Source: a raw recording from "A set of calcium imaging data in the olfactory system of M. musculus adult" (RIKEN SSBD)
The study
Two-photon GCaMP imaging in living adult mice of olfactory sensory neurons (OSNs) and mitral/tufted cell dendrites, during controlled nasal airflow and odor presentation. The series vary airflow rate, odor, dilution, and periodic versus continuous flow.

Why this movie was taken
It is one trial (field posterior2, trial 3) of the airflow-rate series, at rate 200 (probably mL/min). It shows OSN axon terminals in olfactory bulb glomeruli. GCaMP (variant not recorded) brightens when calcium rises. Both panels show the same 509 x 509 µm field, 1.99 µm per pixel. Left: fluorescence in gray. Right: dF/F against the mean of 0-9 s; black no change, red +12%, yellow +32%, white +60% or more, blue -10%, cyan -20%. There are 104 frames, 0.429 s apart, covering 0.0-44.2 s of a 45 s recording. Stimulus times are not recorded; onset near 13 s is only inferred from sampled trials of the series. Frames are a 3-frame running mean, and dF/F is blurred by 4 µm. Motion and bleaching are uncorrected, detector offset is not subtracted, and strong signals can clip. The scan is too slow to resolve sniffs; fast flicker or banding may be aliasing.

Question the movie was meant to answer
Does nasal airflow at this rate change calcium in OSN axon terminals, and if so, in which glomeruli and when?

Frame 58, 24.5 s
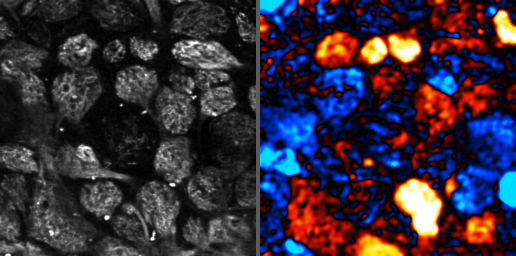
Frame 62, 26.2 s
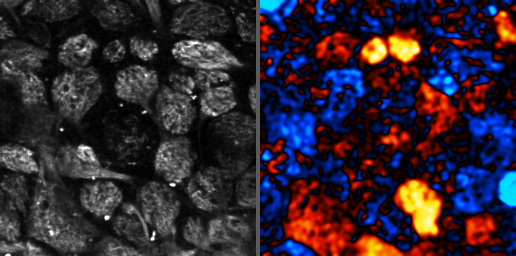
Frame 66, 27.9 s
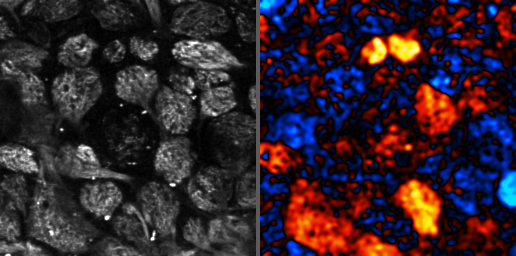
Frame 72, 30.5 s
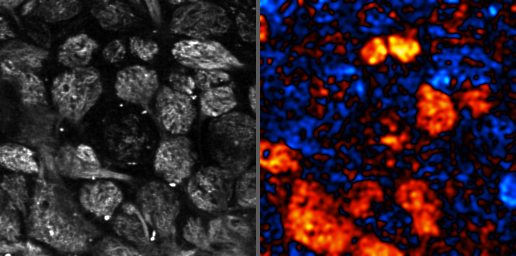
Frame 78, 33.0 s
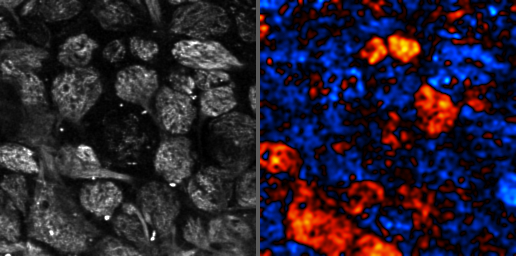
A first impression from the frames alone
A second, delayed calcium rise after probable flow end is shared by glomeruli with opposite responses during flow. Seen: the evoked signal falls to about 7% in the large lower-left and central-right glomeruli by about 25 s. Both then climb again to about 14% by 30.5 s. Over the same seconds the left-edge glomerulus, suppressed during flow, crosses baseline and reaches about 13%, and the dim central and lower-midline-left ones fill in. The upper-row, upper-right corner and strongest glomeruli only decay. Inference: this looks like a separate post-flow process (off-response, changed breathing, or release from common inhibition) acting on a subset that the on-response does not predict. GCaMP decay or bleaching cannot make a decaying signal rise again. Breathing-driven input aliased by the slow scan remains possible.

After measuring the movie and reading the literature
Nerve-ending calcium climbs again after airflow stops
In one recording from a mouse's smell centre, about half of the patches of nose-nerve endings that dimmed during a probable puff of air, and a few that had brightened, grew brighter again over about six seconds after it seemed to end, and one dimmed cluster clearly rose above its starting level.

This is one trial with no recorded stimulus times, no respiration trace and no sibling movie, so repeatability and cause are untested.

Moving air alone can drive olfactory sensory neurons. Here their terminals respond from about 13.5 s with either sign, and signals begin to fall at about 23.6-24.0 s, which I infer is the end of flow.

What is seen. Five of the six listed glomeruli then climb. The large lower-left goes from 7.4% at 25.3 s to 14.2% at 31.3 s and central-right from 6.9 to 15.7%. The left-edge one, about -16% during flow, crosses zero near 26 s and reaches 13.7%. Their gray-panel rises are 5.5 to 13.6 standard deviations of each region's own quiet-period change. The bottom-edge glomerulus instead falls and flattens. In automatic segmentation the event is mainly recovery: 16 of 32 suppressed regions pass, only two of them overshoot, and only 1 of 24 excited regions (lower-left) passes the strict threshold, with central-right near it.

Artefacts. In-plane shift stays below 0.2 pixel, and left-edge rises in strips away from the frame border. The three-frame mean cannot create a six-second climb; more averaging shrinks it. Axial motion and a calcium-insensitive change remain untested.

Interpretation. The best account, inferred, is a slow suppressive or adapting process outlasting flow, uncovered once excitation decays. In its favour, the three hand-drawn excited risers had sagged to 0.39-0.48 of peak during flow, while non-risers held at least 0.69. Against it, of seven automatic regions that sagged as much, four did not rise at all; the correlation (rho -0.46) is no better than with late-flow level; half-rise times range from 26.2 to 30.0 s; and a shared component improves fits only modestly. Release alone also does not explain the left-edge overshoot. So the reader's separate post-flow process is plausible but not shown to be single or shared. Changed breathing is the main rival, followed by slowly clearing odor and two unrelated events.

Literature. The probable source paper could not be read. The nearest opened result is in fly sensory axons, where negative odor responses are sometimes followed by positive off responses (PMC5960692). In mice, anticorrelated off responses are reported for mitral and tufted cells (PMC13066794). What is left as new is a mouse sensory-terminal example with airflow, including a few excited glomeruli that fall and rise again. It is a lead, not a result.

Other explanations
1. Changed or resumed nasal breathing after flow, or other new drive: about 27%. For: overshoot; mixed on-signs; slow shared fluctuations. Against: must be glomerulus-specific, begin within 1-2 s and last about 6 s. Respiration unrecorded, so it cannot be excluded.
2. Ambient or line odour, humidity or temperature clearing slowly: about 12%. For: slow decays, fitted tau 3.8 s (strongest) and 6.5 s (upper middle). Against: a simply decaying stimulus should not make a falling signal rise unless high levels inhibit and low levels excite.
3. Two unrelated events, ordinary recovery of suppressed glomeruli plus a late rise in a few others: about 11%. For: unequal timing and the poor sag prediction.
4. Motion, focus, bleaching, clipping or processing: about 5%. The 3-frame mean spans 1.3 s and cannot make a 6 s climb; widening it further to 3 or 5 frames only shrinks the rises (left-edge 34.3 to 32.4, x218,y100 5.6 to 2.9). The 4 um blur is far smaller than a glomerulus. The colour panel clips strong responses, but risers are below the clip and the gray panel agrees. Detector offset changes amplitude, not direction. Not excluded: axial motion and a calcium-insensitive change, as there is no reference channel. Aliased breathing could make ripple; a 6 s alias in selected glomeruli is unlikely but untested.

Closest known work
Nearest: PMC5960692 (passages opened), Drosophila ORN axon terminals: two acids give negative responses in some glomeruli, sometimes followed by positive off responses. Same: sensory axons, suppression then positive after-response. Left as new: mouse, airflow rather than odor, and a fall-then-rise in 3 excited glomeruli.
PMC13066794 (passages opened): mouse mitral/tufted dendrites and locust neurons, anticorrelated ON and OFF patterns; says rebound is unlikely to come from sensory-neuron inhibition alone and that pure OFF responses are seldom seen in ORN input (said of the insect AL circuit). Differs: postsynaptic cells, odor.
PMC13116878 (passages opened): airflow contributes to resting glomerular activity; no off-phase in passages read.
PMC7335155 (passages opened): discusses OSN-terminal inhibition and presynaptic GABA-B in mice; no rebound in passages read.
PMC3027679 (passages opened): rat bulb output follows nasal airflow; no off-phase in passages read.
PMC11021479 (opened) and PMC5676773 (opened, no match): nothing on rebound found.

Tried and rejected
In-plane motion, loss of texture, border effect and running-mean effect: each failed to explain the rises. Slow indicator decay: cannot reverse sign. Bottom-edge membership: rejected. My first statement that most suppressed regions brighten: narrowed to 16 of 32. My first statement that sag during flow marks the risers: weakened by 4 of 7 sagging automatic regions that do not rise, so the reader's 'on-response does not predict' is neither proven nor refuted. The hand-ROI sag correlation (rho -0.74) was set aside: it mixes suppressed and clipped ROIs. A first superpixel script failed. Opening a sibling trial failed.

